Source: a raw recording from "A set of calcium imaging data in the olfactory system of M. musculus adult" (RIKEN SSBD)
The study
Two-photon GCaMP imaging in living adult mice of olfactory sensory neurons and of mitral/tufted cell dendrites in olfactory bulb glomeruli, under controlled nasal airflow. The series vary airflow rate, odor, odor dilution, and periodic versus continuous airflow.

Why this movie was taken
It is one trial of many, with octylamine 1:100 and periodic airflow, one artificial sniff per 0.6 s. The cells (mitral/tufted dendrites), odor, dilution and airflow are inferred from file labels and signals; the GCaMP variant is not recorded. Both panels show the same 509 x 24 µm strip, 0.66 µm per pixel. Top (gray): fluorescence, fixed contrast, gamma 0.8, lightly smoothed. Bottom: dF/F against the mean of 47-52 s, 4 µm blur: black no change, red +30%, yellow +80%, white +150% or more, blue -25%, cyan -50%. There are 207 frames, 0.106 s apart, each the mean of 3 scans, covering 47.0-68.8 s of a 76 s recording. Stimulus times are not recorded; onset near 54 s is inferred from other sampled trials. There is no motion or bleaching correction, detector offset is not subtracted, and the fixed scale can clip large changes. The narrow strip shows only part of the tissue.

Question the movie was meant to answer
Does fluorescence along this strip change around odor presentation, and if so where, when, and with what relation to the artificial sniffs?

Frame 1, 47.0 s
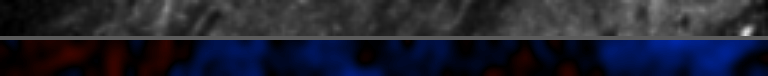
The strip most likely crosses the glomerular layer of the olfactory bulb, where mitral and tufted cells spread their dendritic tufts to meet sensory axons. Each artificial sniff draws air over the nasal epithelium. Odorant that binds receptors there makes sensory neurons fire and release glutamate onto the tufts. The depolarized dendrites admit calcium through voltage-gated channels and NMDA receptors, and GCaMP brightens, while periglomerular and short-axon cells limit the response by inhibition. In other work, sensory neurons also respond to airflow itself, so sniffing can pattern bulb activity without odor. This trial asks which dendrites octylamine recruits or suppresses, and whether their calcium follows the 0.6 s cycle, which GCaMP's slow decay may blur.

The system is now probably before odor. Resting GCaMP outlines mottled neuropil, streak-like processes that may be dendrites, and dark gaps that could be vessels or unlabelled cells. Calcium signal sits modestly below its baseline average in broad patches, most clearly in the neuropil near the compact bright structure at one end, and slightly above it in the dimmer tissue at the other. Such weak, regional differences fit a phase of sniff-locked or spontaneous activity, but noise or slight movement could also produce them; one frame cannot decide.

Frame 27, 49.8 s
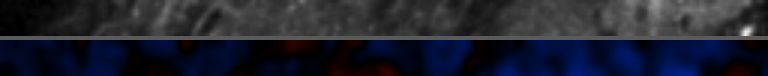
Airflow probably already paces these dendrites before the inferred odor onset. A patch of neuropil beside the compact bright structure, probably one glomerulus, rises and falls about every 0.6 s: five peaks between 47.1 and 49.5 s reach roughly 15-20% above average, and the troughs fall about as far below. The patch is about 95 µm wide, glomerulus-sized, and cycles together up to a sharp border, as expected if the tufts of sister mitral/tufted cells share input from one receptor type. Its neighbour swings by about 10% and peaks slightly earlier. The dim end swings by about 6% in step with the patch, while the neuropil between the dim end and mid-strip peaks about 0.1 s later.

In other work, artificial sniffing of plain air excites sensory axons in about half of glomeruli [PMC13116878]; ambient odor drawn in with each sniff would look the same. Tissue motion at the airflow rate could add to the rhythm, but the bright structure itself does not cycle and the regions differ in timing, so most of it is probably calcium. The troughs need not be inhibition, since the baseline average includes the peaks.

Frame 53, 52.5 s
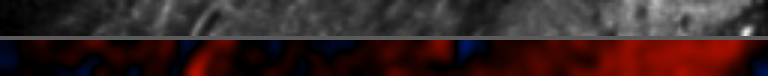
The probable glomerulus beside the compact bright structure keeps cycling with each 0.6 s airflow period, at an unchanged size, before the inferred odor onset. Its GCaMP signal peaks 15-20% above average at 50.2, 50.8, 51.3, 52.0 and 52.5 s and falls 15-20% below in between. So regular a rhythm, with no slower wave visible, makes airflow-driven sensory input the likeliest pacemaker, although no airflow record confirms it.

The neuropil between the dim end and mid-strip follows the same period but peaks just under 0.1 s later, reaching about 9% at 50.2-50.3 and 52.1 s, whereas mid-strip neuropil rises almost together with the glomerulus and the neighbour on its other side slightly earlier. Different glomeruli may receive their input, or its local inhibition, at different moments of the sniff; slower calcium entry in some dendrites could also delay them. A streak-like process near the dim end brightens roughly with the sniff, which could be its own calcium or a slight focus change. The steady bright structure argues that movement is not the main source of the rhythm.

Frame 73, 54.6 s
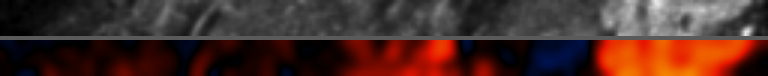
The probable glomerulus beside the compact bright structure breaks out of its airflow rhythm at 54.6 s, probably because octylamine has begun to drive its sensory axons. Until then it cycles as before, with peaks about 20% above average at 52.6, 53.2, 53.8 and 54.3 s, and by 54.5 s its GCaMP signal has returned to average. Within the next 0.1 s it jumps to about 40-50%, at the phase where the airflow cycle predicted a trough of about -15%. Odor input therefore probably reaches these tufts earlier in the cycle than the airflow response, or simply overrides it.

Mid-strip neuropil rises to about 15%, locally nearly 30%, at 54.6 s, also where a trough was due, suggesting a second responsive glomerulus. The tissue between them sits only 3% below average, no lower than its ordinary trough at that phase, so there is no sign here of lateral inhibition. Such sharply regional departures from the rhythm are hard to explain by a focus shift.

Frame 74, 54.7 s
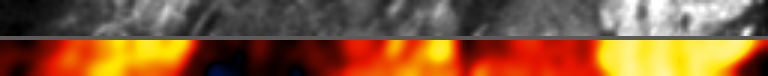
Octylamine input probably now recruits several glomeruli in sequence. In the dim tissue toward the far end from the compact bright structure, a stretch of dendritic neuropil about 100 µm wide goes from almost no change to roughly 60-80% above average within 0.1 s, as expected if a near-synchronous volley of sensory axons depolarizes its tufts. The glomerulus beside the bright structure, which broke from its rhythm at 54.6 s, now reaches about 100%, and the mid-strip neuropil about 40%, locally 70%. This staggered order could reflect differences in receptor affinity or local inhibition, though unequal thresholds for visible GCaMP signal could mimic it.

The neuropil between the last two, slightly below average at 54.6 s, now rises about 30%. Its dip was probably just the airflow trough before excitation arrived. Another zone, between the dim-end and mid-strip responders, stays near average. With sharp borders around it, a strip-wide focus shift cannot explain the pattern.

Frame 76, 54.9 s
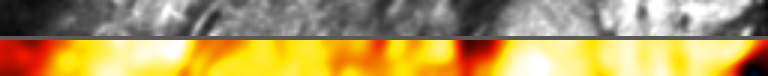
Octylamine now drives nearly the whole strip within a fraction of one 0.6 s sniff, but the glomeruli follow different time courses. The zone between the dim-end and mid-strip responders, near average at 54.7 s, reaches about 25-30% at 54.8 s and roughly 80% at 54.9 s, so it is a late responder, not the unresponsive zone it seemed. The neuropil next to the glomerulus at the bright structure jumps from about 30% to nearly 100% in one frame, then more slowly to about 125%, locally near 150%.

The first glomerulus levels off near 120% after 54.8 s, while the mid-strip neuropil is still climbing, from about 40% to 65%. In the first glomerulus the input volley or calcium entry is probably flattening while weaker or later sensory inputs reach threshold elsewhere; feedback inhibition or GCaMP saturation could also flatten it. The dark gap between the mid-strip and neighbouring responders changes much less, which argues against a uniform brightness artefact, although scattered light may widen the responses.

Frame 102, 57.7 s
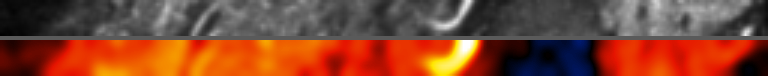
After the shared onset, the glomeruli split into different response modes. The neuropil next to the glomerulus at the bright structure gives a single burst: its calcium falls from about 125% to 30% by 55.4 s and to baseline by 55.9 s. It then returns to small sniff-paced swings of about 10% around a level 5% above average, much like its pre-odor rhythm. Its neighbour and the dim-end glomerulus instead pulse with every 0.6 s sniff, peaking near 100% at 55.6, 56.1, 56.7 and 57.3 s and falling to about 30-60% in between. The burst zone may receive rapidly adapting input or local inhibition. In other work, suppressed mitral/tufted calcium usually accompanied reduced glutamate input, and adapting input was common [PMC8059884], so a change in sensory drive is at least as likely.

The late responder pulses too, about 0.14 s behind, with peaks of 70-90%. It is therefore later in the sniff, as its slower onset suggested.

The looped process beside the dark gap brightens only after the neuropil, climbing over about 0.7 s from 55.3 s to exceed 150% by 56 s, and stays bright through peaks and troughs. Sustained calcium in that dendrite is likely, since texture elsewhere stays in register, though a local focus change remains possible.

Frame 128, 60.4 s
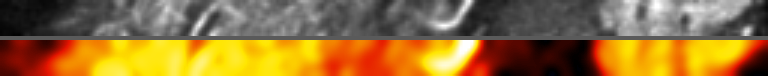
The responding glomeruli keep up sustained, sniff-paced activity. Octylamine probably reaches the epithelium with each airflow pulse, so receptor drive still recurs nearly six seconds after the onset. The glomerulus beside the compact bright structure swings between about 25-35% and 85-95%, with peaks at 57.9, 58.5, 59.2, 59.7 and 60.4 s. The troughs stay above baseline, so calcium or GCaMP decay outlasts each sniff. Its peaks have eased from about 110% at 56.1 s to just under 90%, perhaps through mild sensory adaptation.

The late responder keeps its own timing, peaking near 80% at 58.1, 58.7, 59.3 and 59.9 s. At 59.1 s it is still rising, at about 50%, while the dim-end glomerulus is already at its peak near 90%. The steady lag of about 0.14 s could come from weaker or slower input or from local inhibition.

The burst zone does not regain its burst, moving only between about -5% and +14% in step with its neighbour's sniffs. Swings this close to its pre-odor size suggest airflow input persists there without much added odor drive, though neighbours' out-of-focus light could contribute.

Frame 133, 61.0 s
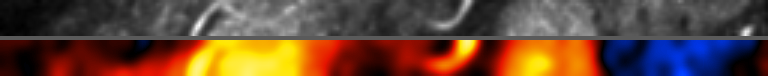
The odor drive is probably ending, and the burst zone fires as its neighbours fall silent. The glomerulus beside the compact bright structure declines steadily from nearly 90% above average at 60.4 s to about 13% below at 61.0 s, where the sniff rhythm predicted another peak. The dim-end glomerulus sinks from about 85% to 15% and the mid-strip neuropil from 50% to 13%. Their sensory axons probably missed a volley about ten sniffs after onset, leaving calcium to clear.

The burst zone, near 5% through 60.7 s, jumps to about 45% at 60.8 s and 65% at 60.9 s, locally over 80%, filling a sharply bounded, roughly 65 µm patch. This peak falls at its usual sniff phase, so the sniff that fails to excite its neighbours probably excites this zone. Release from local inhibition or from odor suppression of its own sensory neurons could unmask the airflow input; a true off response is also possible, and cells near glomeruli can fire at odor offset in other work [PMC3578271]. The opposite changes across one border argue against a focus shift.

The late responder stays near 75% and skips its usual trough, so drive or calcium clearance differs among glomeruli, while the looped process weakens.

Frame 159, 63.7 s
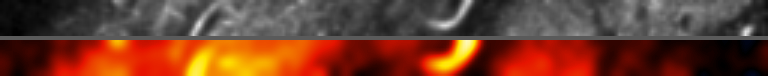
After the probable odor offset the airflow goes on pacing the tissue, but the glomerulus beside the compact bright structure is suppressed. It stays about 20-30% below average from 61.1 to 62.5 s, lower than its pre-odor troughs on average, with only a small bump at 62.1 s. It then pulses on the sniff phase to about 20% at 62.8 s and 45% at 63.3 s. Its neighbour, the burst zone, meanwhile peaks at 40-47% with every sniff, at 61.5, 62.1, 62.7 and 63.3 s, dropping to 7-16% in the early troughs. The airflow therefore did not stop; sensory adaptation or post-odor inhibition of the first glomerulus fits better. The burst zone's revival is now a repeated sniff response about twice its pre-odor size, rather than one rebound.

The late responder holds at roughly 50-60%, locally more, with little modulation, too long for GCaMP decay alone. The dim-end glomerulus climbs from near baseline at 61.3 s to about 40% at 63.0 s, almost without cycling. Lingering odor or disinhibition could sustain them, so drive ends unevenly. The looped process still brightens once per sniff, but about 0.3 s after the neuropil peaks. That may be late input to its own dendrite or a local focus shift; the bright structure does not cycle.

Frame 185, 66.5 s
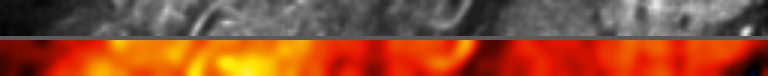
Airflow probably paces the glomerulus beside the compact bright structure again, and more strongly than before odor. From 63.7 s its calcium peaks at every sniff, growing from about 50% at 64.0 s to 60% at 65.1 to 66.4 s, with troughs rising from near baseline to 15-20%. The swings are larger than before odor and ride on a raised level. Residual octylamine could do this, and incomplete odor clearance gives small transients after odor in other work [PMC6597857]; post-inhibitory excitability could too. The burst zone pulses with peaks of about 45-55%, slightly ahead of its neighbour, as it was before odor.

The dim-end glomerulus has changed timing. It now peaks at about 50-60% at 64.3, 64.8, 65.3 and 66.1 s, near each of its neighbour's troughs, roughly 0.25 s later in the sniff than during odor. Weaker input as odor clears, or altered inhibition, could delay its tufts. Tufted and mitral cells also prefer different sniff phases in other work [PMC7378796], so a different mix of active cells is possible. The late responder remains near 55-60% with small sniff swings, indicating continued drive or lasting disinhibition, though focus drift could add an offset.

The looped process fades gradually and still brightens late in each sniff.

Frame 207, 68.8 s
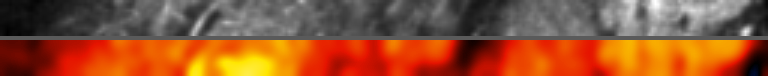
Airflow probably now paces two glomeruli about half a sniff apart. The glomerulus beside the compact bright structure reaches about 60% above average at 66.9, 67.6, 68.2 and 68.7 s and falls to 13-19% in between. On the 0.6 s cycle, these peaks and troughs keep its odor-period phase. The burst zone keeps pulsing almost with it, slightly ahead, to about 50%.

The dim-end glomerulus does the opposite, rising to about 60%, locally 80%, at 66.6, 67.2, 67.9 and 68.4 s, in its neighbour's troughs. The repetition confirms its changed timing, a delay of about 0.27 s in the 0.6 s sniff, probably through delayed sensory input, altered inhibition or a different set of active tufts. A common focus rhythm would move both regions together, so it is an unlikely sole cause.

The late responder stays near 55-60%, locally almost 90%, with little modulation. Sustained drive, disinhibition or focus drift remains possible; it has not recovered when the movie ends.

The looped process sinks almost to the level of its surroundings by 68.8 s, consistent with its calcium slowly clearing, although slow focus drift could also dim it.

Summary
Airflow carries odorant to sensory neurons, whose axons excite mitral/tufted dendrites within glomeruli, while local interneurons limit the response. GCaMP reports the resulting dendritic calcium. Before odor, the probable glomerulus beside the compact bright structure already cycled every 0.6 s, about 15-20% either side of its average, probably paced by airflow; other regions cycled less, some slightly earlier or later. At 54.6 s it broke from this rhythm, and by 54.9 s nearly the whole strip had responded, consistent with octylamine arrival. Responses then diverged. The neighbouring burst zone fell back by 55.9 s to small, pre-odor-like swings, while the first and dim-end glomeruli pulsed with every sniff and the late responder followed about 0.14 s behind. At 60.8-61.0 s the pattern reversed, probably at odor offset: the burst zone fired while the first glomerulus sank below average. The first glomerulus stayed 20-30% low until 62.5 s, while the burst zone kept responding to each sniff, so airflow continued. Afterwards the first glomerulus resumed larger pulses than before odor, the dim-end glomerulus peaked roughly half a sniff later, and the late responder remained raised.

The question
Yes for the change, mostly for its sniff relation. Fluorescence clearly changes around the inferred odor time: most of the strip brightens between 54.6 and 54.9 s, beginning beside the compact bright structure and at mid-strip. The 54.6 s frame shows this uneven onset, 57.7 s the burst zone back at baseline amid active neighbours, 61.0 s the reversal, and 68.8 s incomplete recovery. A 0.6 s rhythm runs through the movie, explaining about 97% of the first glomerulus's variation before and during odor, with phases that differ between regions. Locking to the artificial sniff is very likely, but unproven without airflow timestamps. Attribution to octylamine also needs recorded valve times and blank trials. Sideways movement stays below about 0.3 µm and the bright structure does not cycle before or after odor, so motion is a minor concern, but depth shifts were not measured and may affect the looped process.

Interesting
1. The burst zone fires at onset, returns to small sniff-paced swings while odor drives its neighbours, then gives sniff responses about twice their pre-odor size from 60.8 s to the end. Local inhibition released at offset could explain this, but so could reduced sensory input during odor: in other work, suppressed mitral/tufted calcium nearly always came with suppressed glutamate input [PMC8059884]. The sequence is clear, the mechanism open. Repeat trials with varied odor duration, image glutamate or sensory axons there, and silence periglomerular or short-axon cells.

2. The dim-end glomerulus peaks with the first glomerulus before and during odor, then about 0.25 s later once its rhythm returns after about 63-64 s. The shift repeats over at least seven cycles, so confidence that it happened is high; its cause, whether delayed input, altered inhibition or a different mix of mitral and tufted dendrites, is a guess. Record airflow, and image sensory axons and identified mitral and tufted cells in the same glomerulus.

3. The late responder holds at about 55-60% above average, locally almost 90%, from 61 s to the end without declining and with little modulation. Lingering odor, persistent excitation or lasting disinhibition could sustain it. The elevation is clear, but focus drift remains possible, so confidence in a neural cause is moderate. Extend recording, add a calcium-insensitive reference fluorophore, and image sensory axons together with the dendrites.

